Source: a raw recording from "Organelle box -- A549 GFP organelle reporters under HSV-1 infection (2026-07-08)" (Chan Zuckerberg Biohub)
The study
Live A549 human lung adenocarcinoma cells, each well carrying one GFP-tagged organelle marker, are imaged uninfected or with mCherry-tagged herpes simplex virus 1 (HSV-1) at MOI 3, on an Andor Dragonfly spinning-disk confocal.

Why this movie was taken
It is one of 32 infected fields (wells B3, C3) filmed with this marker, beside 18 uninfected fields (wells A3, D3); it was not chosen for what it shows and may be uneventful. Four panels show one field. Top left: GFP-tagged TOMM70, a mitochondrial outer membrane marker (maximum projection, which may not span the cells' whole depth). Top right: label-free phase, one plane. Bottom left: viral mCherry, which fills infected cells, one plane. Bottom right: Hoechst (DNA), one plane. Seven frames, at 0, 3, 6, 9, 12, 15 and 18 h after virus was added; 0.351 µm per pixel. Cells can move, divide or detach unseen between frames. Fluorescence is shown at gamma 0.7 with fixed contrast, and the brightest parts can saturate; bleaching, drift and focus are not corrected. Fields of one well may overlap and are not independent replicates.

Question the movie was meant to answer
Do the mitochondrial marker, cell shape, nuclei and viral mCherry signal change over 18 h after virus is added, and if so when and in which cells?

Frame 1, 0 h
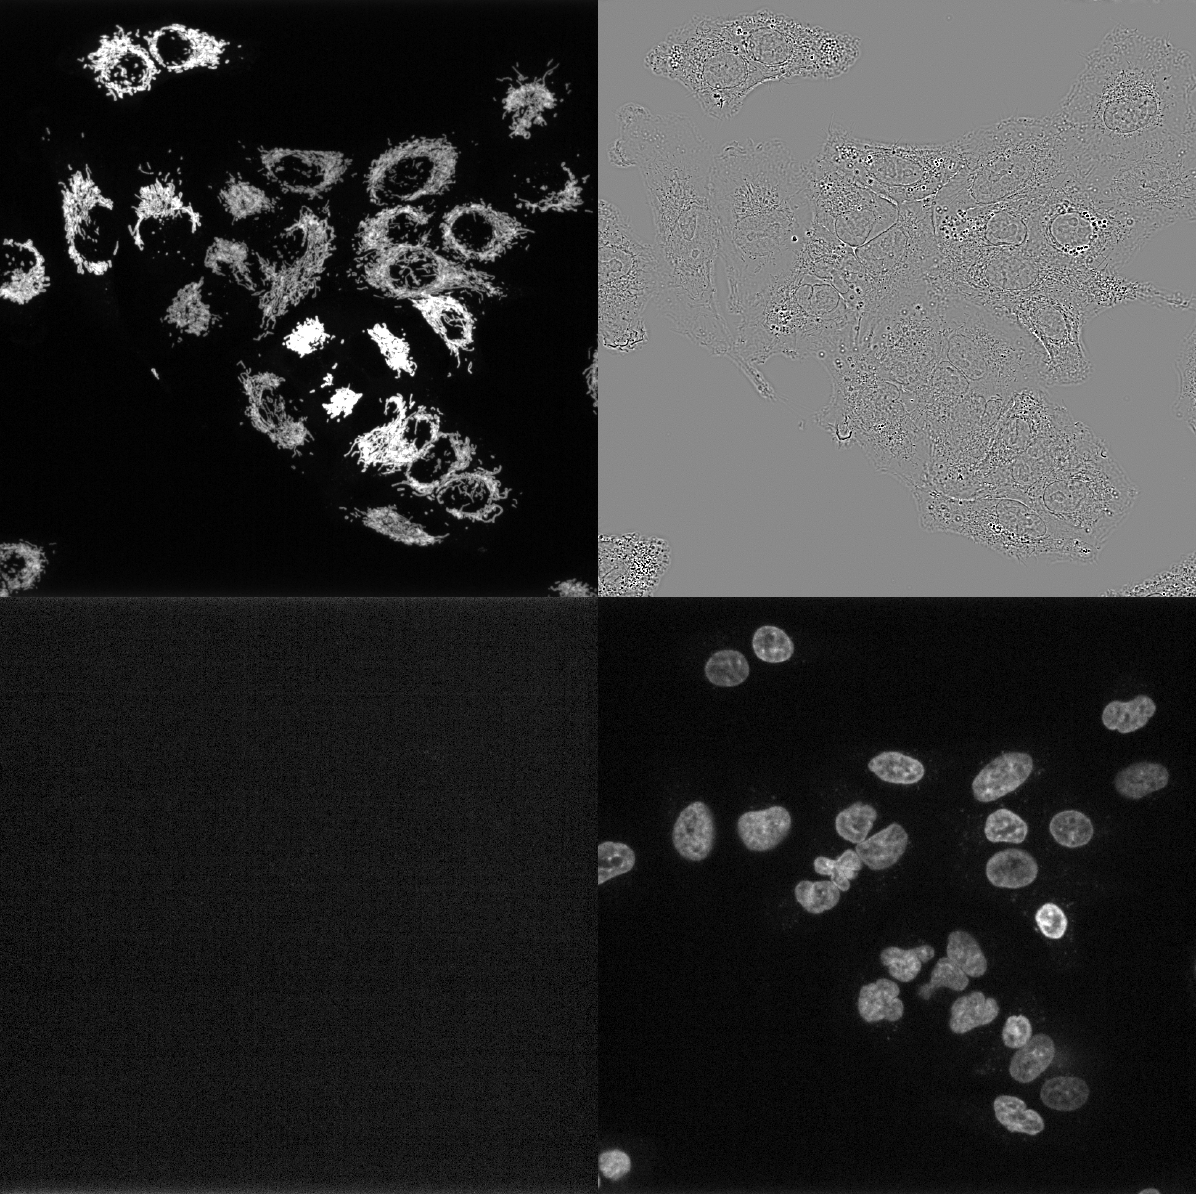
These A549 cells are lung epithelial tumour cells, spread in a loose island with free substrate around it, and they have not yet begun to express the virus: the mCherry panel holds only background, as expected at the moment of addition. TOMM70 sits in the mitochondrial outer membrane, where it receives proteins for import, so the GFP tag outlines each cell's mitochondria. In most cells these form threadlike networks packed around the nucleus and thinning toward the edge, the usual result of fusion, fission and transport along microtubules. A few cells in the middle of the island carry much brighter, compact clumps. Uneven tag expression probably contributes to the brightness, and neither feature can be a response to infection this early.

Nuclei show textured interphase chromatin, and several in the island's centre are lobed or notched, a pre-existing irregularity to keep separate from later viral damage. Phase shows flat cells, some loaded with perinuclear granules, perhaps lipid droplets or other vesicles.

From other work, HSV-1 capsids travel along microtubules to nuclear pores and release DNA, which is transcribed and replicated in the nucleus. At MOI 3, random delivery predicts that about 95% of cells receive infectious virus. The test is when each cell lights up, and whether its mitochondria, nucleus and shape change with it.

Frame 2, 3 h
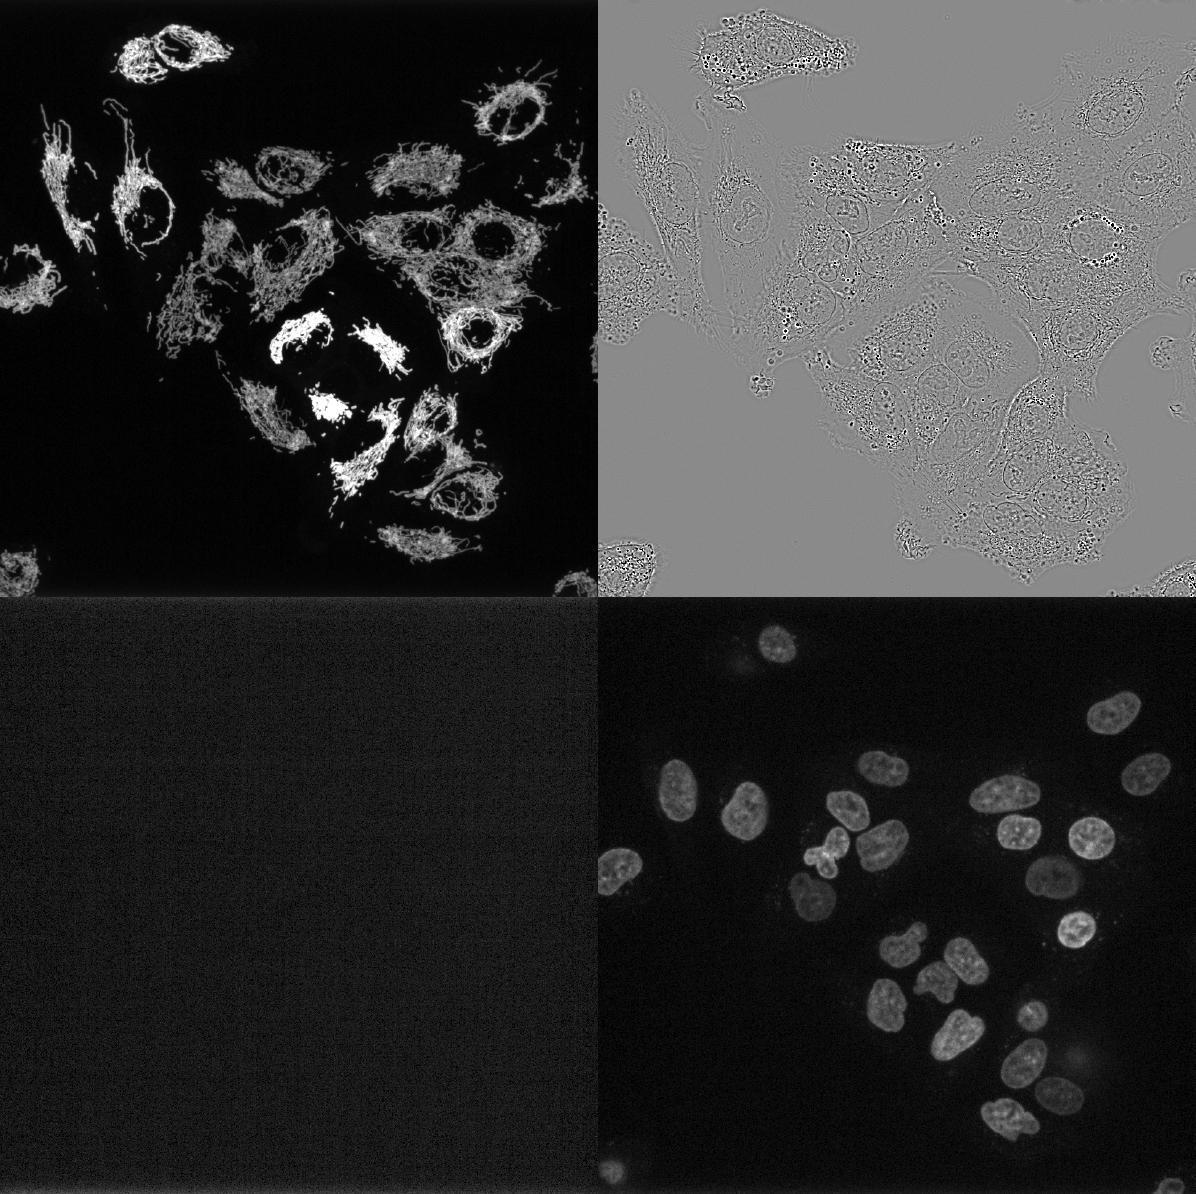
The mitochondria lengthen and spread while viral mCherry stays at background, so no cell shows detectable reporter yet. TOMM70 now outlines longer, more separate tubules in most cells. In the two cells along the island's left side, which have themselves elongated, long mitochondrial strands extend toward one end, probably along microtubules. The very bright clump nearest the left column has opened into a crescent beside its nucleus, while the other very bright clumps stay compact. Fusion outpacing fission would explain the lengthening. Two other infected fields lengthen in the same interval and three uninfected fields do not, so recovery from handling alone is a poor explanation; an early effect of the virus or of something else in its inoculum is more likely, and this comparison cannot tell those apart.

The cells have shifted and remain spread. Nuclei keep textured chromatin, and several outlines look smoother, though some stay lobed. One nucleus of the upper pair has faded, more likely out of plane than lost.

From other work, immediate-early HSV-1 transcription can start within these hours, so dark cells may already be infected; mCherry must still accumulate and mature.

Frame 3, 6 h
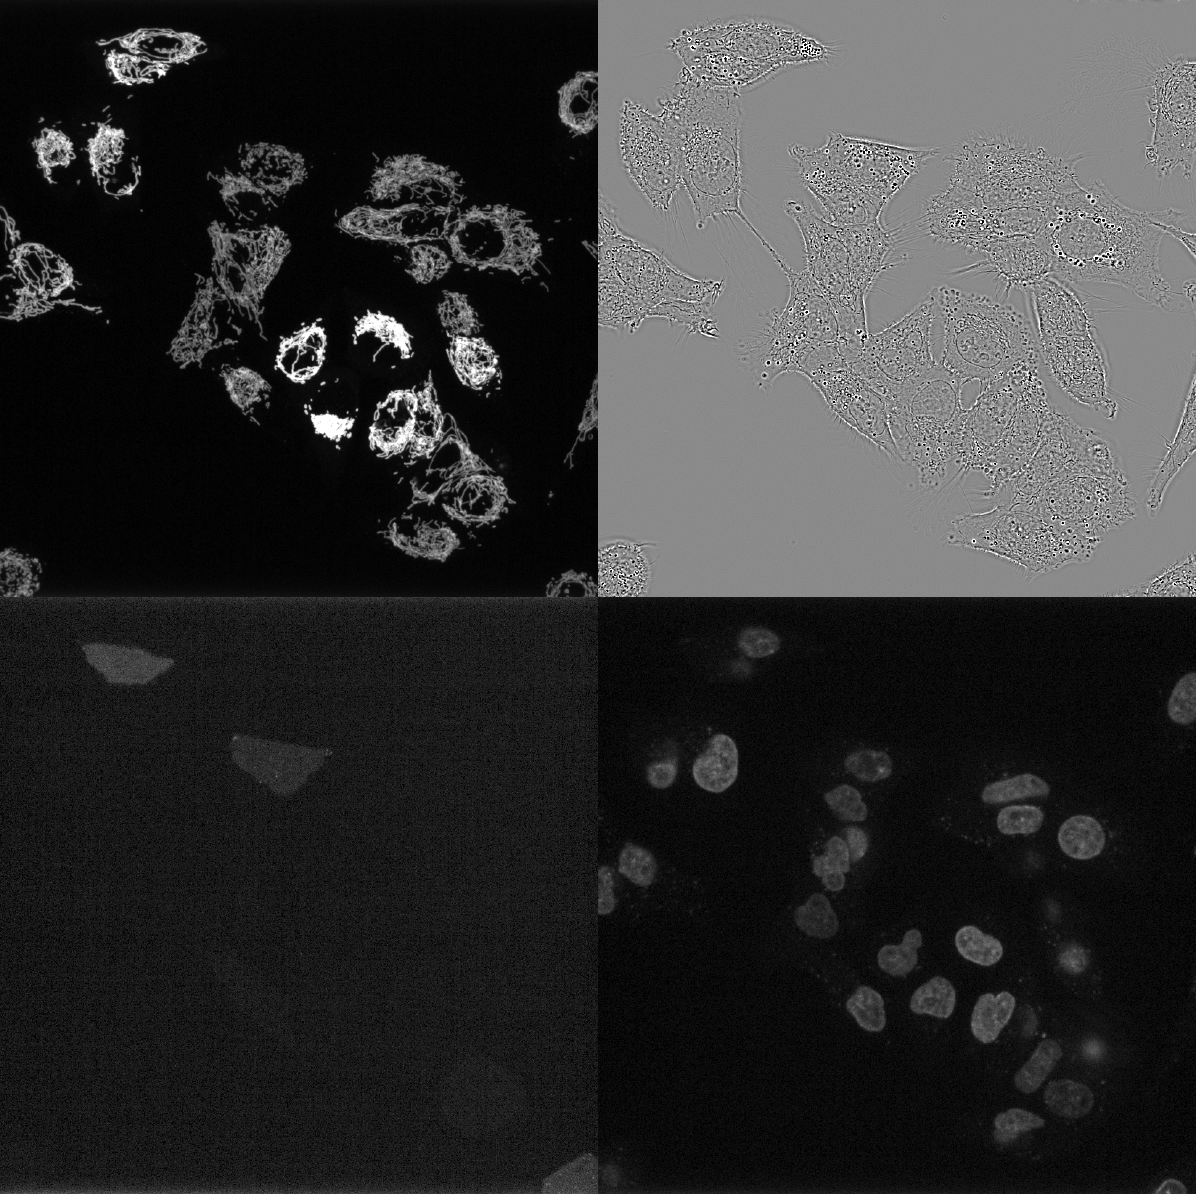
Viral gene expression is now detectable, but only in a minority of cells. mCherry fills the lower cell of the upper pair (the one with the out-of-plane nucleus), more weakly a cell at the island's upper edge, and a cell cut by the lower right corner. Two more, an elongated cell at the island's lower left and a lower-cluster cell outlined around a single nucleus, are just above background. At MOI 3 most cells should have received virus, so this stagger probably reflects differing dose, timing of nuclear entry and reporter build-up.

Many cells, mostly dark, have pulled in their margins, leaving spiky retraction fibres and opening gaps. Uninfected cells keep spreading over the same hours and another infected well also contracts, so this is probably a response to the inoculum that precedes visible reporter. Total TOMM70 signal also drops by about a quarter, as in other infected but not uninfected fields; lost protein, or mitochondria leaving the imaged depth as cells thicken, could explain it.

Mitochondria change unevenly. The upper-edge positive cell has shorter pieces, the dark left pair lost its long strands as those cells shortened, and many dark cells keep long tubules. The 3 h crescent has closed into a ring, while a second very bright cell now forms a crescent over its nucleus (the crescent cell from here on). Nuclei in focus retain textured chromatin.

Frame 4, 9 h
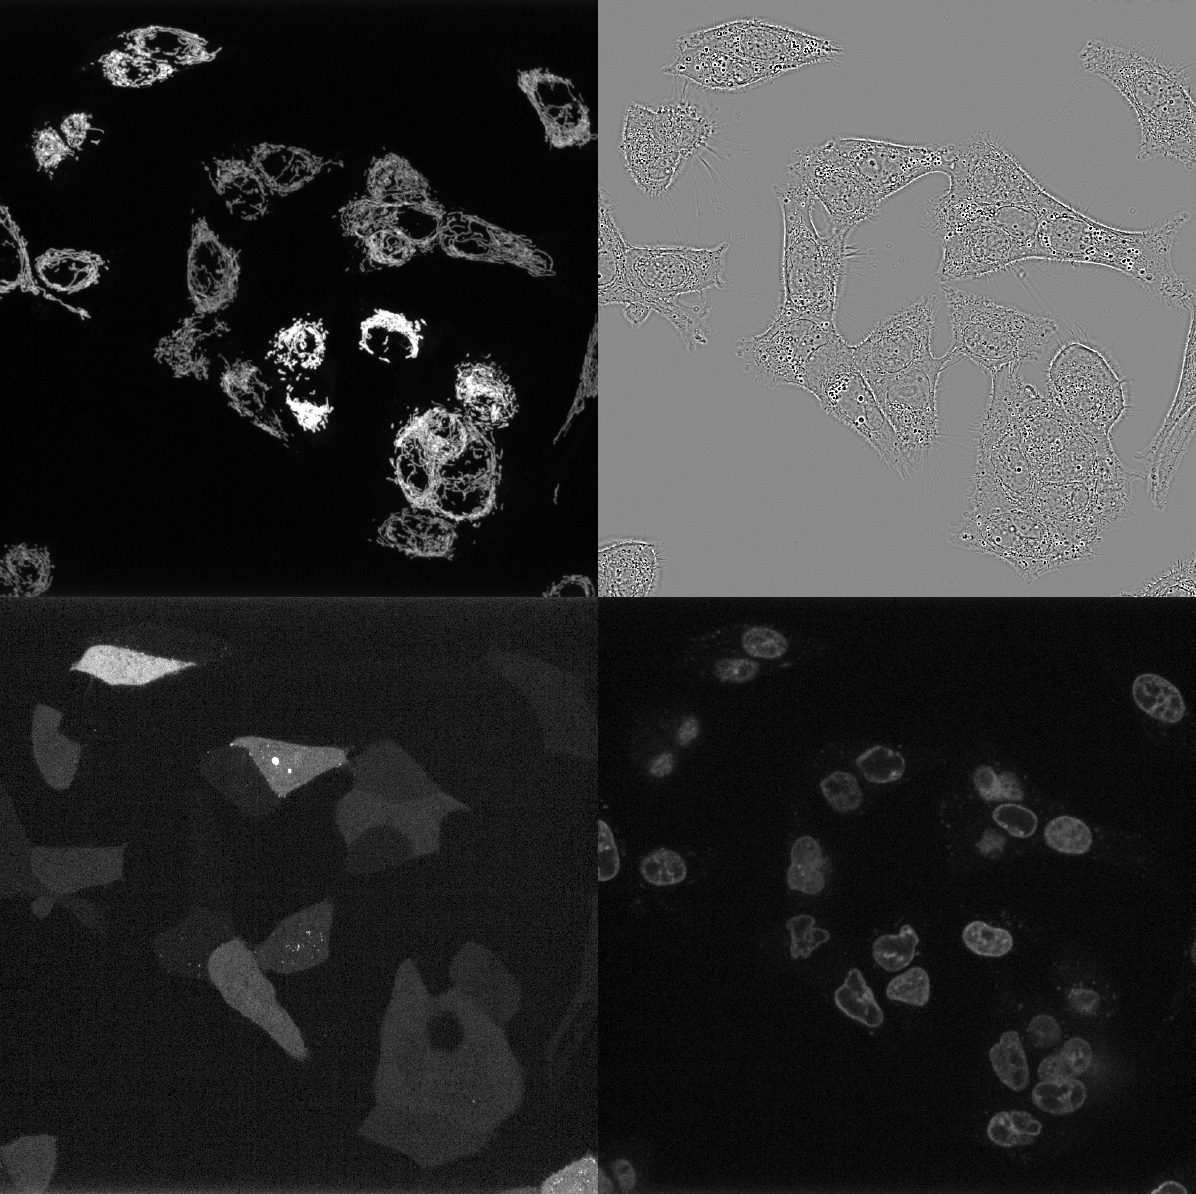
Viral gene expression has spread to most cells. mCherry now appears at very different levels, and the cells positive at 6 h have brightened, with the lower cell of the upper pair strongest. This fits staggered starts after a shared inoculum better than secondary spread; onsets more than 3 h apart occur in other work even at MOI 5 (PMC5671993).

Nuclei are changing too. In several positive cells, including the upper-edge cell and the elongated one in the lower left of the island, chromatin now lines the rim around a darker interior, probably pushed there by growing viral replication compartments. The mCherry-dark crescent cell keeps textured chromatin.

Mitochondria respond unevenly: in the very bright central cell, now positive, the connected ring has broken into short rods, consistent with fission. The upper-edge cell, with shorter pieces at 6 h, again has long tubules, as do the upper pair and the upper-right cell.

In the lower cluster, three nuclei lie in one territory of mCherry even to within about a tenth, inside a shared mitochondrial envelope, although only one of them was in a faintly positive cell at 6 h. Cell fusion, driven by viral glycoproteins in other work, is a good explanation, though unproven. The lowest and upper-right cells are dimmer across visible borders and lie outside it; the dark hole holds a nucleus with its own mitochondria, a separate mCherry-negative cell.

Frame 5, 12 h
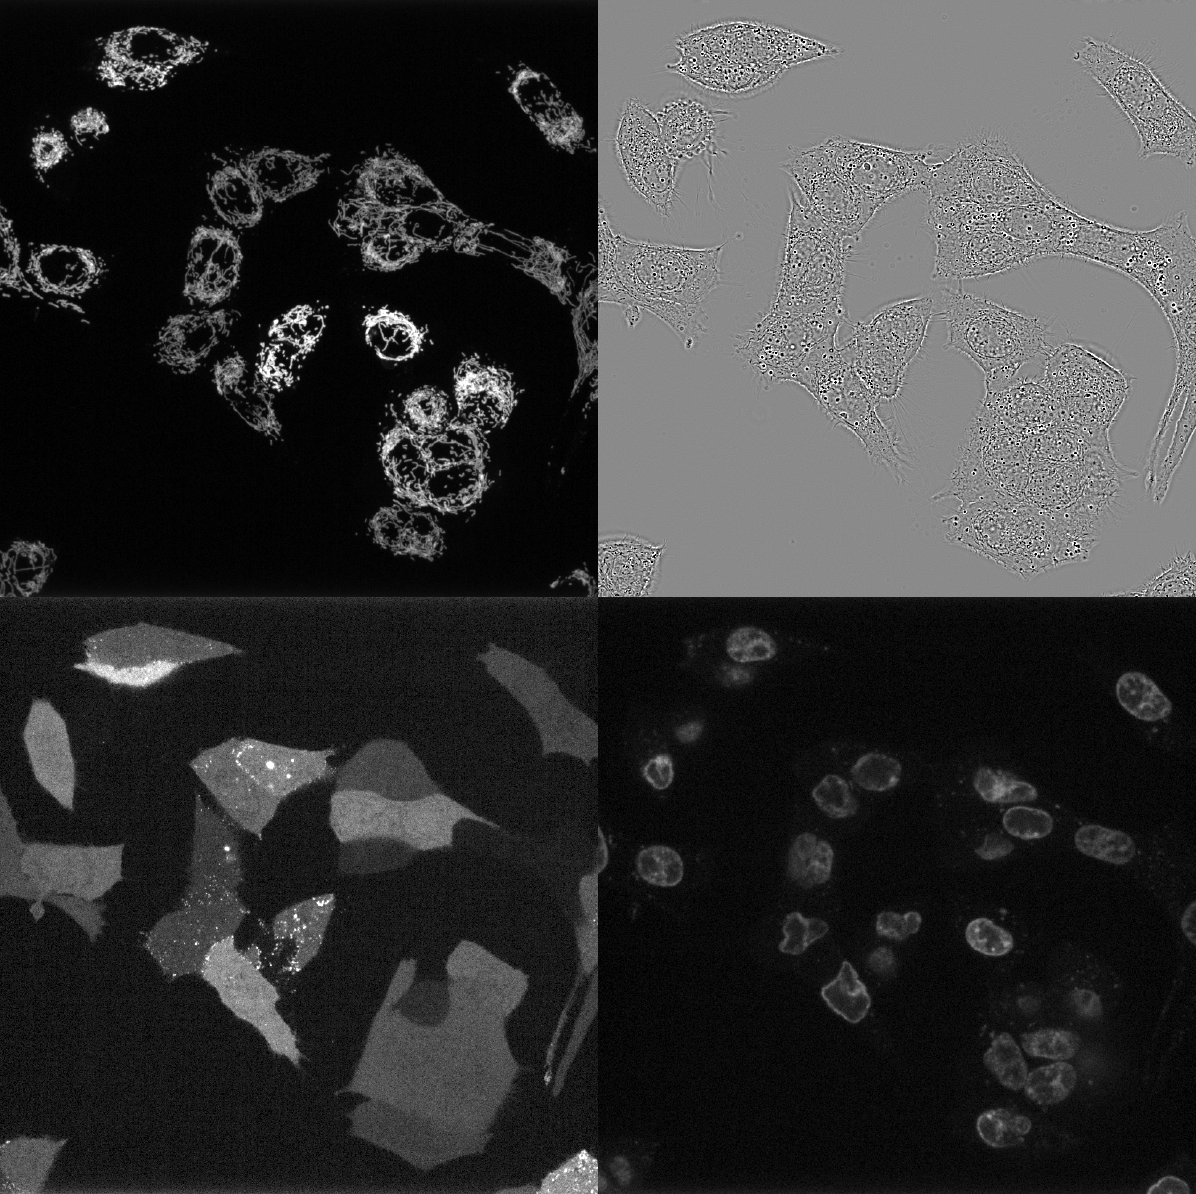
Mitochondria now shorten in cells that kept long tubules at 9 h: in the upper pair, the upper-right cell and, less fully, the isolated left cell, TOMM70 networks break into short rods, consistent with fission. The upper-edge and left-column cells still keep tubules curving around their nuclei, so the change is cell by cell. The mCherry-dark crescent cell has closed its network into a ring.

Viral expression deepens and reaches cells that were dim or dark at 9 h, including the upper member of the upper pair and the left column; the cell reaching toward the right edge is just above background. The strongest cell of the upper pair has narrowed to a sliver beside its neighbour, suggesting retraction or overlap. The two upper-edge cells, clearly unequal at 9 h, are now closer in mCherry, probably because the neighbour is catching up. In the lower cluster the former hole is a weakly positive separate cell.

Replication compartments probably keep growing: chromatin frames dark spaces in the upper pair's larger cell and rims the nucleus of the left pair's elongated cell. The crescent cell's chromatin is also moving to the rim, without detectable mCherry.

Puncta multiply in the central positive cell and around the adjoining dark patch, which holds a nucleus and very bright mitochondria and so is another, still nearly negative cell; they may be vesicles or mCherry-containing fragments.

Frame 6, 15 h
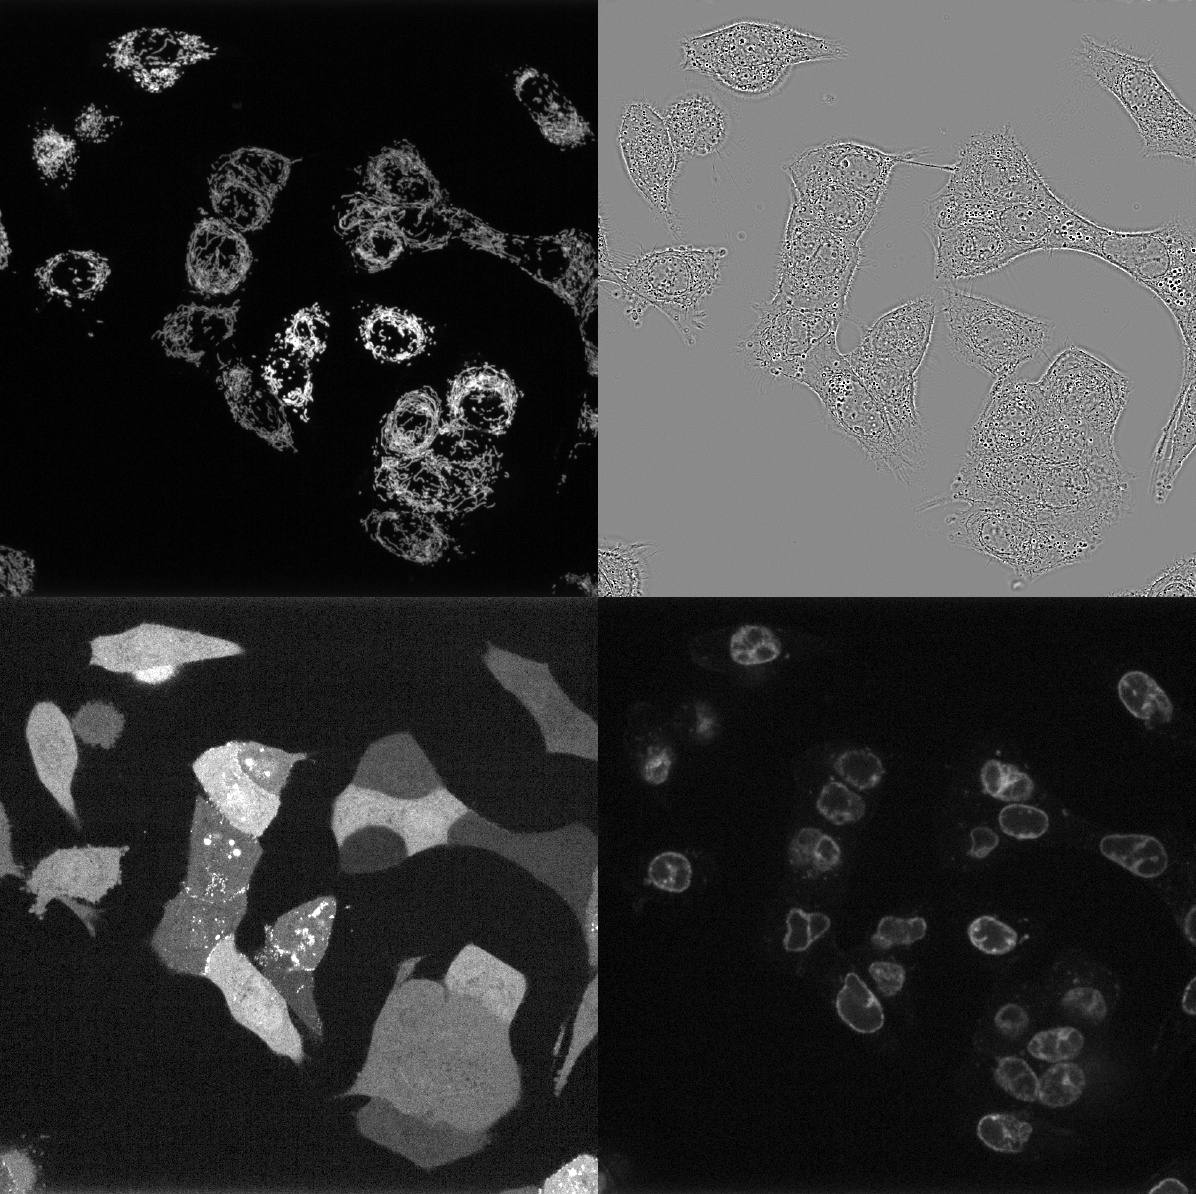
Viral expression is now almost universal. mCherry newly fills the rounded cell of the left pair and the dark patch beside the central cell, and strengthens in the cell reaching toward the right edge. The crescent cell stays at background. Late starters overtake early ones: the upper-edge cell that was positive first has stopped brightening, while its neighbour has nearly tripled and passed it across a clear border, which shows that these two have not fused. Final level is therefore not set by onset time alone.

The dark compartments framed by chromatin in the upper pair's larger cell persist as its mCherry rises steeply, and similar compartments now appear in the cell reaching right. The crescent cell's chromatin is now clearly rimmed around a dark interior despite the absent reporter. In the lower cluster the former hole now matches the central mass, by catching up or by fusion.

Mitochondria do not follow mCherry level. The weakly positive former-gap cell has coarse clumps, the dark crescent cell's ring has broken up and the isolated left cell's network is shorter, yet upper-edge and left-column cells keep long tubules curving around their nuclei.

Puncta enlarge and line borders of several dimmer cells. They may be lysosomes, since mCherry resists degradation there, perhaps holding material from neighbours. Infected cells remain largely attached.

